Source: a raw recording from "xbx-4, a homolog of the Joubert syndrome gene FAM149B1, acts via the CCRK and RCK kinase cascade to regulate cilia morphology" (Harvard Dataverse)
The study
The authors film GFP-tagged XBX-4 in sensory cilia of live C. elegans, in wild type and in dyf-18 mutants (DYF-18 is the worm's CCRK kinase), and make kymographs to measure particle velocities. The collection covers cilia of AWA and other amphid neurons (head) and of phasmid neurons (tail). All deposited recordings are included, whether or not the authors used them for kymographs, so neither movement nor its absence should be assumed.

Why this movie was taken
It is one of the dyf-18 mutant phasmid recordings, for comparison with wild type. The tail is imaged at the phasmid cilia. Grey is XBX-4::GFP, expressed from the xbx-4 promoter (promoter and tag order inferred from the file name); dendrites and tissue autofluorescence may also appear. Single panel, one channel (488 nm), one focal plane: 279 frames, 0.301 s apart, 0 to 83.6 s; 512 x 512 px, 0.133 µm per pixel. No stimulus is recorded; age, immobilisation and body orientation are unknown. Light smoothing, fixed contrast with gamma 0.5 (brightest spots may clip); no bleach, drift or focus correction applied here. Brightness is not comparable between movies.

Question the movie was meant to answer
How is XBX-4::GFP distributed in dyf-18 mutant phasmid cilia, and does any of the signal move along them over time?

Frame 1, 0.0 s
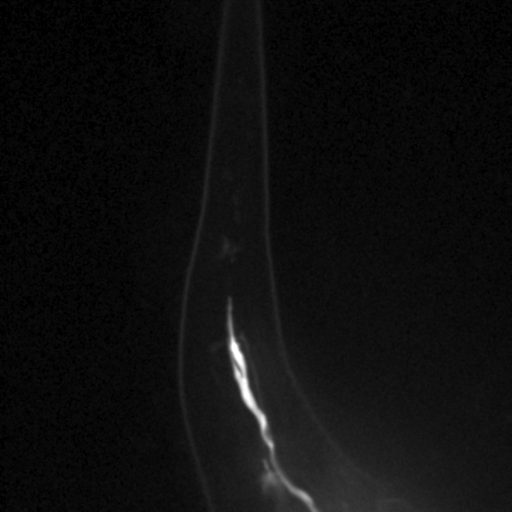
The phasmids are paired chemosensory organs in the worm's tail. On each side, the PHA and PHB neurons send dendrites backward, and each dendrite ends in a cilium lying in a channel made by glia. In wild type, kinesin-II and OSM-3 carry intraflagellar transport (IFT) trains to the tip at roughly 0.5 to 1.3 µm/s, and dynein brings them back. Other work shows that CCRK and MAK-type kinases, DYF-18 and DYF-5 in the worm, restrain cilium length, stabilise cilium shape and help regulate IFT. The experiment asks where XBX-4 goes without DYF-18, and whether it travels along the axoneme or simply fills the cilium.

Here XBX-4::GFP loads a continuous process pointing toward the tapering tail tip. It is strongest in a thick stretch that splits into two closely apposed strands, probably the PHA and PHB cilia, and weaker in a single thin extension about 5 µm long, probably a distal ciliary segment. Toward the body it continues into a sinuous process, probably dendrite. So loss of DYF-18 does not exclude XBX-4 from what appear to be cilia. With no base marker, I cannot place the cilium–dendrite boundary or judge length. The near-saturated stretch could hide individual particles, and one frame cannot show transport.

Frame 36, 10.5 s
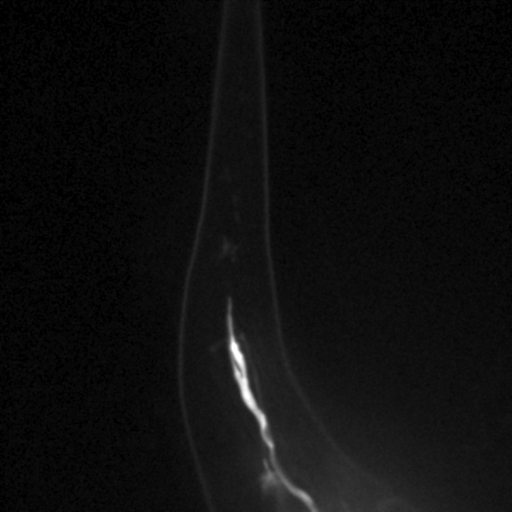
XBX-4::GFP keeps its overall layout in this dyf-18 mutant over the first 10 s, but part of it moves slowly toward the tip. A faint concentration of signal creeps along the inner half of the thin extension, from about 1 to 2.5 µm beyond the thick stretch, at roughly 0.2 µm/s. Another creeps tipward at about 0.27 µm/s along the dimmer of the two strands between about 6 and 12 s. Both rise only about 5 to 15% above the standing pool, so they are tentative, but they suggest XBX-4 riding on something slower than normal IFT; kinesin-II, the slow IFT kinesin, moves at about 0.5 µm/s in worm cilia (PMC7018031).

The swellings and bends along the process toward the body do not move. They are stationary features: local XBX-4 pools, or places where the neurite widens, twists or overlaps its neighbour.

The signal has dimmed by about 5 to 10% along the whole process, most simply bleaching rather than XBX-4 leaving. The faint spur beside the thick stretch keeps its place and brightness.

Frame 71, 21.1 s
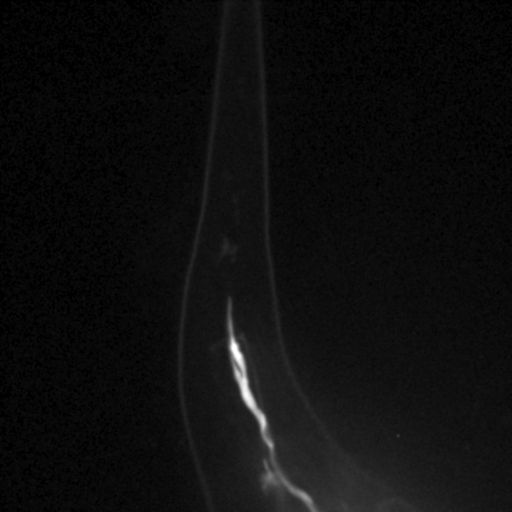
XBX-4::GFP travels along the extension toward its tip in this interval, while the process itself neither lengthens nor retracts. One cluster, about 20 to 25% brighter than the local pool, moves through the outer part of the extension from about 3.2 to 4.6 µm beyond the thick stretch between 15 and 22 s, at roughly 0.2 µm/s. A second, fainter one leaves the thick stretch at about 17 s and has gone about 1 µm by 21 s. A third concentration moves at about 0.16 µm/s along the dimmer strand of the thick stretch.

The shared direction and similar speeds suggest directed, probably motor-driven movement; diffusion would spread a cluster rather than carry it one way. A travelling swelling of the process could look the same, because it would hold more of a freely diffusing protein. The speed is well below wild-type IFT.

The rest of the pool stays put, and the whole process has dimmed by about 12 to 20% since the start, consistent with bleaching. The faint spur stays at the same site.

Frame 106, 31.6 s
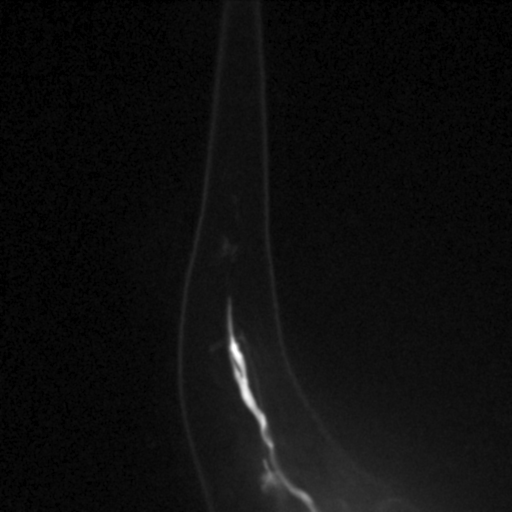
A cluster of XBX-4::GFP crosses the middle of the extension in these 10 s. It moves from about 1.2 µm beyond the thick stretch at 21 s to about 3.4 µm at 31.6 s, at roughly 0.2 µm/s, and stands out more as it enters the dimmer outer part. XBX-4 is therefore not simply a static coat in this dyf-18 mutant: some of it is carried tipward, about five times more slowly than wild-type trains in a distal segment, where OSM-3 alone normally drives transport. Loss of a kinase that helps regulate IFT could slow its carriers, but this recording cannot show that.

No comparable streak comes back. XBX-4 may return by diffusion, or in units too small or too fast to resolve.

The extension tapers to a dim end with no bright bulb. Severe failure of retrograde IFT often makes cargo pile up at ciliary tips in other mutants; if this is a true tip, no such pile-up is present, although that does not prove normal retrograde transport.

The paired strands and presumed dendrite hold their places.

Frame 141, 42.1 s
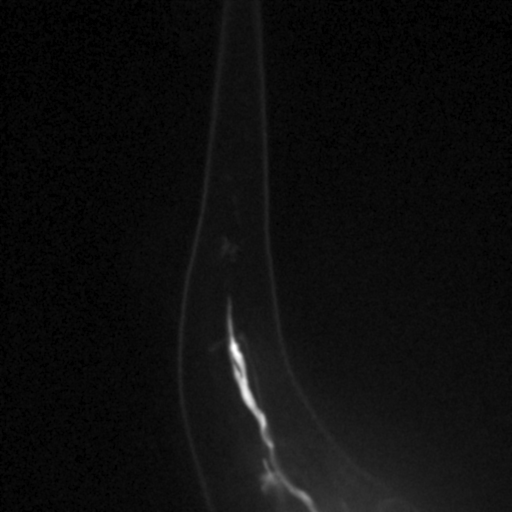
One XBX-4::GFP cluster finishes crossing the extension and the next sets out. The first slows into the outer part, about 4.4 µm beyond the thick stretch, and fades there by about 38 s without leaving a bulb, so the XBX-4 it carried probably disperses or is released near the end. At about 38 s a new cluster leaves the thick stretch and has moved about 1 µm by 42 s, roughly 0.15 µm/s. In this dyf-18 mutant the extension therefore appears to be supplied in slow, separate deliveries on top of a standing pool.

The whole process is dimmer by about a quarter since the start, while the surrounding tail tissue has hardly changed. Bleaching of GFP explains this better than XBX-4 leaving the cilium.

A much dimmer thin line beside the thick stretch, hooked near its distal end, has faded in step with the main process. It is therefore more likely another process carrying a little XBX-4::GFP than autofluorescent tissue. The faint spur has not faded this way and may be autofluorescence.

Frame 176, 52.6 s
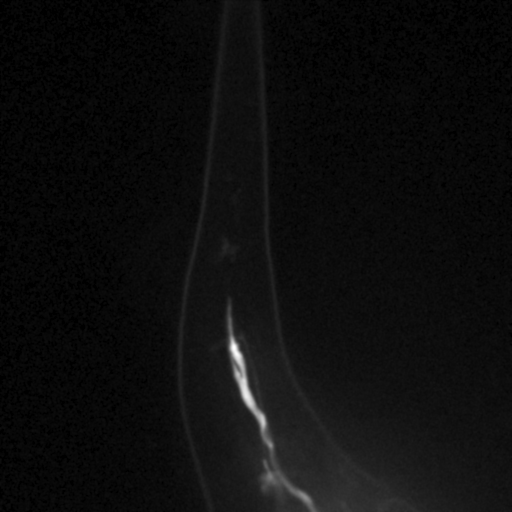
A slow XBX-4::GFP cluster keeps advancing along the extension. It moves from about 1 µm beyond the thick stretch at 42 s to about 2.6 µm at 52.6 s, at roughly 0.16 µm/s, and holds together as a local excess of about 10%. This is steady one-way movement, not flicker: the extension's end and outline stay fixed while the excess shifts along it. Probably a motor carries XBX-4, directly or as cargo of a slow IFT train, but without a labelled motor or IFT protein the carrier is unknown. A wild-type-speed train would have crossed the extension several times over in this interval, and none of comparable brightness is evident.

A blurred patch with a short prong, beside the narrow part of the presumed dendrite, stays put and keeps its brightness while the dendrite has dimmed by about a third. A slow shift of focus toward it, or an unbleached pool there, could explain this; without a second marker, I cannot call it a ciliary base.

The hooked line fades with the main process, as bleaching would predict; the dip in the spur is no larger than its earlier flicker allows.

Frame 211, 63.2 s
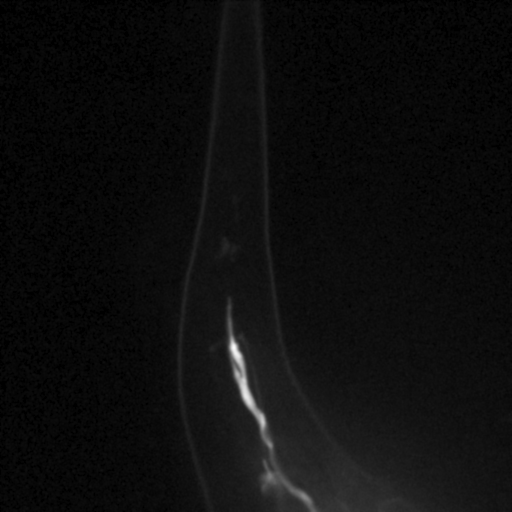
The XBX-4::GFP cluster that left the thick stretch at about 38 s crosses the outer extension here and becomes its most distinct feature. It moves from about 2.6 to 4 µm beyond the thick stretch, quickening to roughly 0.25 µm/s, then lingers near 4 µm and fades at about 62 s. It reaches about 25% above the local pool, largely because the pool is dimmer toward the tip. Its whole trip of about 3.6 µm takes some 24 s, so delivery to the end of this dyf-18 extension is slow. A fainter concentration creeps tipward at about 0.15 µm/s along the dimmer strand of the thick stretch.

The contrast between the thick stretch and the dimmer extension persists. A freely diffusing protein should even out over 5 µm within seconds to tens of seconds. If most XBX-4 is mobile, the step therefore probably reflects less volume in the extension, or only one process continuing in focus; if it is bound, more binding sites in the thick stretch.

A dim patch beyond the extension, toward the tail tip, also stays put and shows no visible link to it, so it may be autofluorescent tissue rather than cilium.

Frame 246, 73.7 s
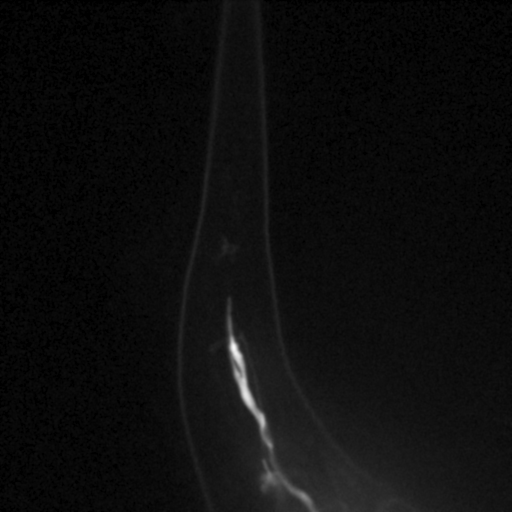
Another slow XBX-4::GFP delivery begins. A faint cluster leaves the thick stretch at about 64 to 66 s and moves about 1 µm along the extension by 73.7 s, roughly 0.14 µm/s. Its excess is only about 5%, so it is the least certain of the series. It follows the previous departure by about 26 s, so resolvable clusters enter this extension only once every 20 s or more. In wild type, many IFT trains normally enter a cilium within ten seconds. In this dyf-18 mutant, either XBX-4 rides only occasional trains, or trains carrying it are infrequent and slow; an IFT marker in the same cilium would separate these.

No return movement and no wild-type-speed train stands out, although trains carrying less than about a tenth of the local signal would be missed. No bulb builds up at the extension's end. The surrounding tail stays still to within about 0.1 µm, so body movement cannot explain or hide these tracks.

The faint spur stays at its site, and the hooked line goes on fading with the main process.

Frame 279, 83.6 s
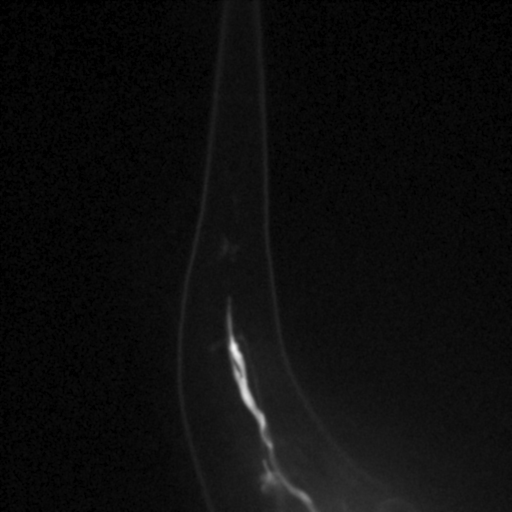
XBX-4::GFP ends the recording in the same layout it began with, and with slow tipward movement still under way. The last faint cluster continues from about 1.6 to 3 µm along the extension, at roughly 0.14 µm/s, and has not reached the end when the recording stops. The paired strands and presumed dendrite hold their places, and no bulb has formed. XBX-4 in this dyf-18 mutant therefore combines a standing pool with occasional slow clusters moving toward the tip. The whole process has lost about a third to a half of its brightness since the start, while tail tissue has changed little, as expected if GFP bleaches.

The thick stretch and extension together span roughly 17 µm, about twice the 7.7 µm reported for wild-type phasmid cilia (PMC12158429). Either the cilia are elongated, as loss of dyf-18 or dyf-5 can cause (PMC9391949), or the thick stretch includes distal dendrite, in which case some of the strongest signal is not ciliary. A transition-zone marker would decide.

Only comparison with wild type can show whether losing DYF-18 causes the slow movement.

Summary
PHA and PHB are paired sensory neurons whose dendrites end in cilia near the tail. IFT motors build and maintain these cilia, and CCRK/MAK-type kinases restrain ciliary length and help regulate IFT. In this dyf-18 mutant, XBX-4::GFP already fills a continuous process at 0.0 s. It is strongest in a thick stretch about 12 µm long, part of which splits into two strands, probably PHA and PHB. It is weaker in a single 5 µm extension toward the tail tip, and continues bodyward into a sinuous presumed dendrite.

On top of this standing pool, faint clusters of XBX-4 move slowly toward the tip. Along the extension, three set out from the thick stretch at about 17, 38 and 65 s and travel at roughly 0.14 to 0.19 µm/s; the first two come within about 1 µm of the end after 21 to 24 s. Weaker tracks appear in the extension before 22 s and in the dimmer strand of the thick stretch. The layout does not change and no bulb forms at the end. The whole process dims by a third to a half by 83.6 s while tail tissue hardly changes, so bleaching is more likely than XBX-4 leaving.

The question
XBX-4::GFP lies along the presumed cilia and dendrite throughout, so DYF-18 is probably not essential for XBX-4 to enter cilia. Without a base marker, however, the thick stretch could include dendrite.

Part of the signal does move. The clearest cluster crosses the extension from about 38 to 62 s, rising to about 25% above the local pool. All the tracks that can be followed run toward the tip, at 0.14 to 0.27 µm/s, below the roughly 0.5 µm/s of kinesin-II in worm cilia (PMC7018031) and far below faster trains. No return movement stands out, and no wild-type-speed train; trains carrying less than about a tenth of the local signal would be missed. Two other dyf-18 recordings show similar slow tipward tracks, while a third shows none along the process examined. Two wild-type recordings show none in their distal cilia, where repeated slow clusters of 20% excess should have been detectable. This suggests that slow movement goes with the mutant, but the sample is small.

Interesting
1. XBX-4 moves slowly and in one visible direction. It could ride IFT trains slowed by loss of DYF-18, or a separate slow carrier, or a swelling could travel along the process. I am confident of the movement, not of its carrier. A tagged IFT protein or kinesin in the same cilium would decide.

2. The thick stretch and extension together span about 17 µm, roughly twice the 7.7 µm reported for wild type (PMC12158429). The cilia may be elongated, or bright dendrite may be included. The brightest point lies about 7 µm from the tip, within the roughly 6 to 9 µm seen in the two wild-type recordings, which favours some dendrite being included. A transition-zone marker would place the base.

3. Two strands give way to one dimmer extension with no pile-up at its end. PHA and PHB may differ in length or XBX-4 content, one may leave the focal plane, or they may overlap, as phasmid cilia do in their distal segments (PMC5331336). Confidence in unequal cilia is low. A z-stack with a neuron-specific membrane marker would test this, and bleaching and recovery would show how much of the pool exchanges.

